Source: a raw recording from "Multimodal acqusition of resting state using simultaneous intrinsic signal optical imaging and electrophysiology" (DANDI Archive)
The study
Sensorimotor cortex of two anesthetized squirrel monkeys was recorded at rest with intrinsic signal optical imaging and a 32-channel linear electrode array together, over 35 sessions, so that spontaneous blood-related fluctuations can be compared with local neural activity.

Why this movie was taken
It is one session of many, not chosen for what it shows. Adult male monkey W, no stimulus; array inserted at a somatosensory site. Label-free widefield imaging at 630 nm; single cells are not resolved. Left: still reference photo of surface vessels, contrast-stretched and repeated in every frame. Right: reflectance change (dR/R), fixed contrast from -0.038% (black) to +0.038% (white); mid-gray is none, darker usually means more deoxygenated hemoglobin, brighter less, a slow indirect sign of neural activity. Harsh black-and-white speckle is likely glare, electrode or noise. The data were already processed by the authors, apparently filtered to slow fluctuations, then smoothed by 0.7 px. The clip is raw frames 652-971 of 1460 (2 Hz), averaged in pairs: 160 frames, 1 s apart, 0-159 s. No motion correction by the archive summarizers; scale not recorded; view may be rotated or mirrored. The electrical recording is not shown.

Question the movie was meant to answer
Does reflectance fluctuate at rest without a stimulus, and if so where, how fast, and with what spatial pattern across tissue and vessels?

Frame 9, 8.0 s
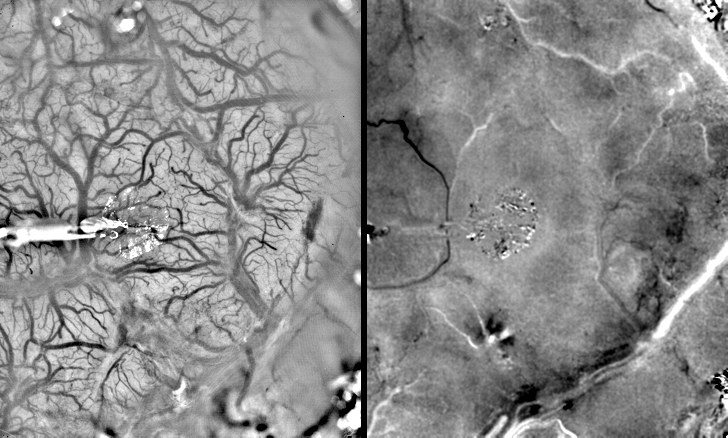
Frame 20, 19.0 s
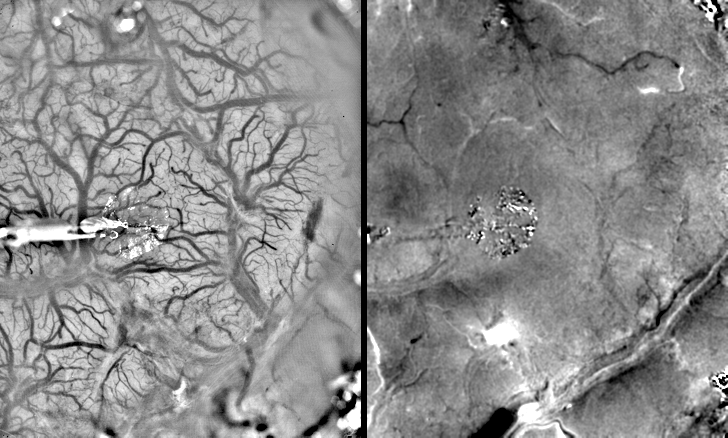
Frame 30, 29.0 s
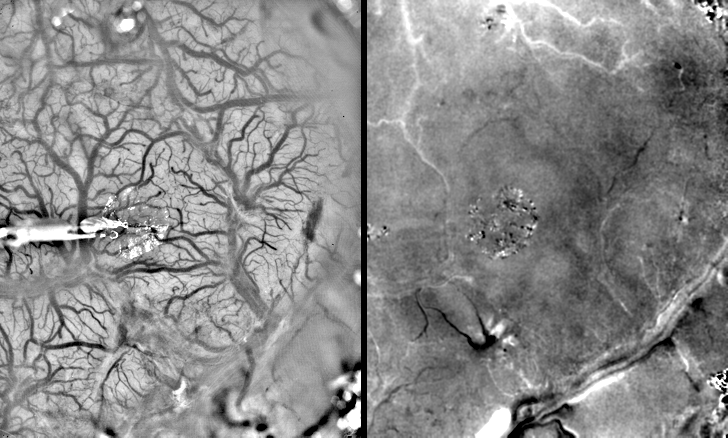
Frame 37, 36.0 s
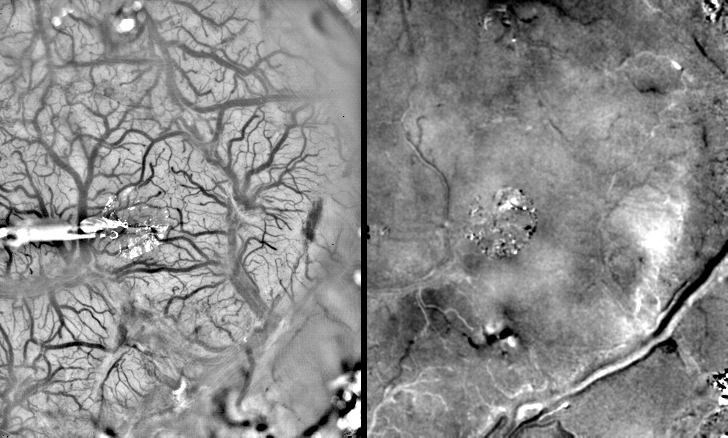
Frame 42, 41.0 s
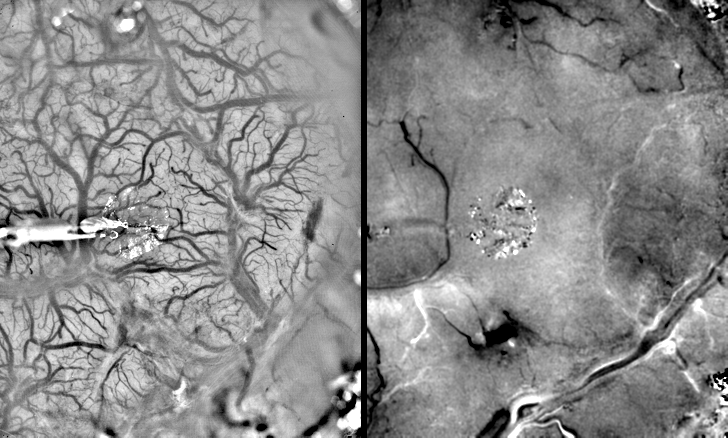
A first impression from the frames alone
Compact deoxygenation events keep returning near an unusual anatomical mark. The notes treat the compact dark cores as separate events. Across the sheets they return to nearly the same place at about 8-13, 45, 75-77, 95, 126-127, 136-140 and 156-159 s. Their centres shift slightly: at 126-127 s the dark shape overlies the elongated mark in the reference photo, and at 13, 77 and 159 s it lies just to the array side. A small dot with paired bright and dark edges also appears at the mark (29, 149 s). The mark could be an emerging vein, an old penetration site or a small bleed. That is inference, but a fixed focus suggests a local vascular or tissue cause rather than random patchiness. Slight movement of a high-contrast mark could explain the small dot, but less easily the soft cores beside it.

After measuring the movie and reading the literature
Slow blood-signal swings strongest beside a dark mark
In one resting, anesthetized squirrel monkey, a patch of cortex beside a dark mark darkened and brightened more strongly than nearby tissue, but the dark events were no more clustered at that patch or at the mark than chance would give, so a special role for the mark was not shown.

The claim that dark events keep returning to a special place failed its most direct test. Inside the vessel bend there are 21 dark minima. Five fall within 14 px of one point beside the mark, and four within 20 px of the mark centre. Centres scattered evenly over the bend do as well in 37% and 35% of draws, and phase-randomised copies of the movie do as well in 40% and 78%. The full recording and the penetration log, which could decide more, were not available.

What is seen is a difference in strength. Tissue near (294,240) swings about 2.1 times the field median, and more than any other low-texture local peak. This peak stays within about 15 px in halves and thirds of the clip. The dark cores at 12, 44, 76, 93 and 159 s are its negative phases. It also swings bright by a similar amount, although bright centres are looser, 2 of 18 within 14 px. A weak bias toward dark events (p=0.09) is therefore neither shown nor excluded.

The mark is not shown to be the cause. The peak lies about 25 px from its centre; cores cover from none to 90% of it. The mark changes as a unit against its flanks and a thin vessel continues from its lower end, so a vein segment is a reasonable inference. The timing between mark and core does not give a direction.

One other session of this animal can be registered. The same bend again fluctuates more than the field, but peaks about 30 px away. That peak is unstable on resampling, and the mark is at the edge of the field, so this neither confirms nor refutes a role for the mark.

Gradient-based motion explains a small share of the soft cores, at most 28% in the core box at one frame; a component resembling the still image reaches 40-50% at a few times and is unexplained. The authors' slow filter helps make any place appear to recur smoothly, and display clipping hides true depth. Neither would place the patch here, but a 160 s excerpt may have caught a temporary hotspot. Artery constriction was not supported (p=0.13); neural drive is untested.

The nearest opened paper, PMC6099526, reports local slow hemoglobin oscillation in human sensorimotor cortex. Beyond it, only the position beside a mark is new, in one clip. No source paper was found. I rate this an ordinary local amplitude difference of low interest.

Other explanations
1. The mark's structure causes the high local amplitude. For: 72% of the mark lies within the >75%-amplitude zone; the peak is stable within the clip; mark and core correlate 0.51-0.52 at lags 0 to +2 s (mark first). Against: the peak is about 25 px from the mark centre; cores can spare the mark; the correlation at -8 s is larger and negative (-0.64), as for any two similar oscillations, so the lag gives no direction. No excess of dark centres at the mark. About 12%.
2. Frame motion. Gradients explain at most 18% of variance in the mark box (median 3%), and in the core box a median of 5% and at most 28% (frame index 136). Adding image brightness raises the core box to 50% at 82 s, 46% at 126 s and 40% at 159 s, so a component resembling the still image is present at some times and is unexplained. Motion as cause of the soft cores about 5%; plausible for the paired dot (313,218), whose signal correlates -0.38 with the core and 0.33 with a weak x-shift proxy.
3. Constriction of the bordering line (taken as an artery): best r -0.47 at lag -1 s, p=0.13; the line is dark at 64 s when tissue is also dark. Not shown.
4. Neural activity: untested; recording not available.
5. Processing: the authors' slow filter (3% of field power above 0.1 Hz) can create smooth, wave-like recurrence in time. Pair averaging and 0.7 px smoothing cannot create a 30-px patch. Clipping touches 2.6% (dark) and 1.2% (bright) of core-box samples and more than 20% of the box in 13 frames, so depths are lower limits. Excerpting 320 of 1460 frames could have caught a temporary hotspot.

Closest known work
PMC6099526 (opened, passages only), the nearest: local regions of slow oxy/deoxyhemoglobin oscillation in human cortex, mainly near sensorimotor strips, periods about 20 s in patient 1, sometimes related to individual vessels. Same: local, slow, two-way swings. Different: human, hyperspectral, narrow stable frequencies; no dark mark. What is left as new: only that in this monkey clip one such patch lies beside a mark; a causal link is not shown.
PMC12715225 (opened, passages only): rat vasomotion near 0.1 Hz, driven by the arterial tree and associated with low tissue oxygen; faster and larger in scale.
PMC5974237 (abstract only): hypoxic micro-pockets in old awake mice; measured as oxygen, far smaller.
PMC12096159 (abstract only): vasomotion loss before microbleeds in mice; no local increase at a mark.

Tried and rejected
Excess clustering of dark centres at core or mark: not found against even spread or phase-randomised copies. My earlier statement that bright events are equally focused: withdrawn, 2 of 18 against 5 of 21 within 14 px. My earlier use of the second session's shifted peak as firm evidence against the mark: weakened, since that peak is itself unstable. Artery-to-core lag: not significant. Motion as full explanation: small share of variance by gradients. A 32 s rhythm from 12/44/76 s: no core minimum near 108 s and one at 93 s. A core on the mark at 126-127 s as the main event: the deepest patch is elsewhere.
Could not run: full 1460 frames, green-light photo, penetration log, electrophysiology.

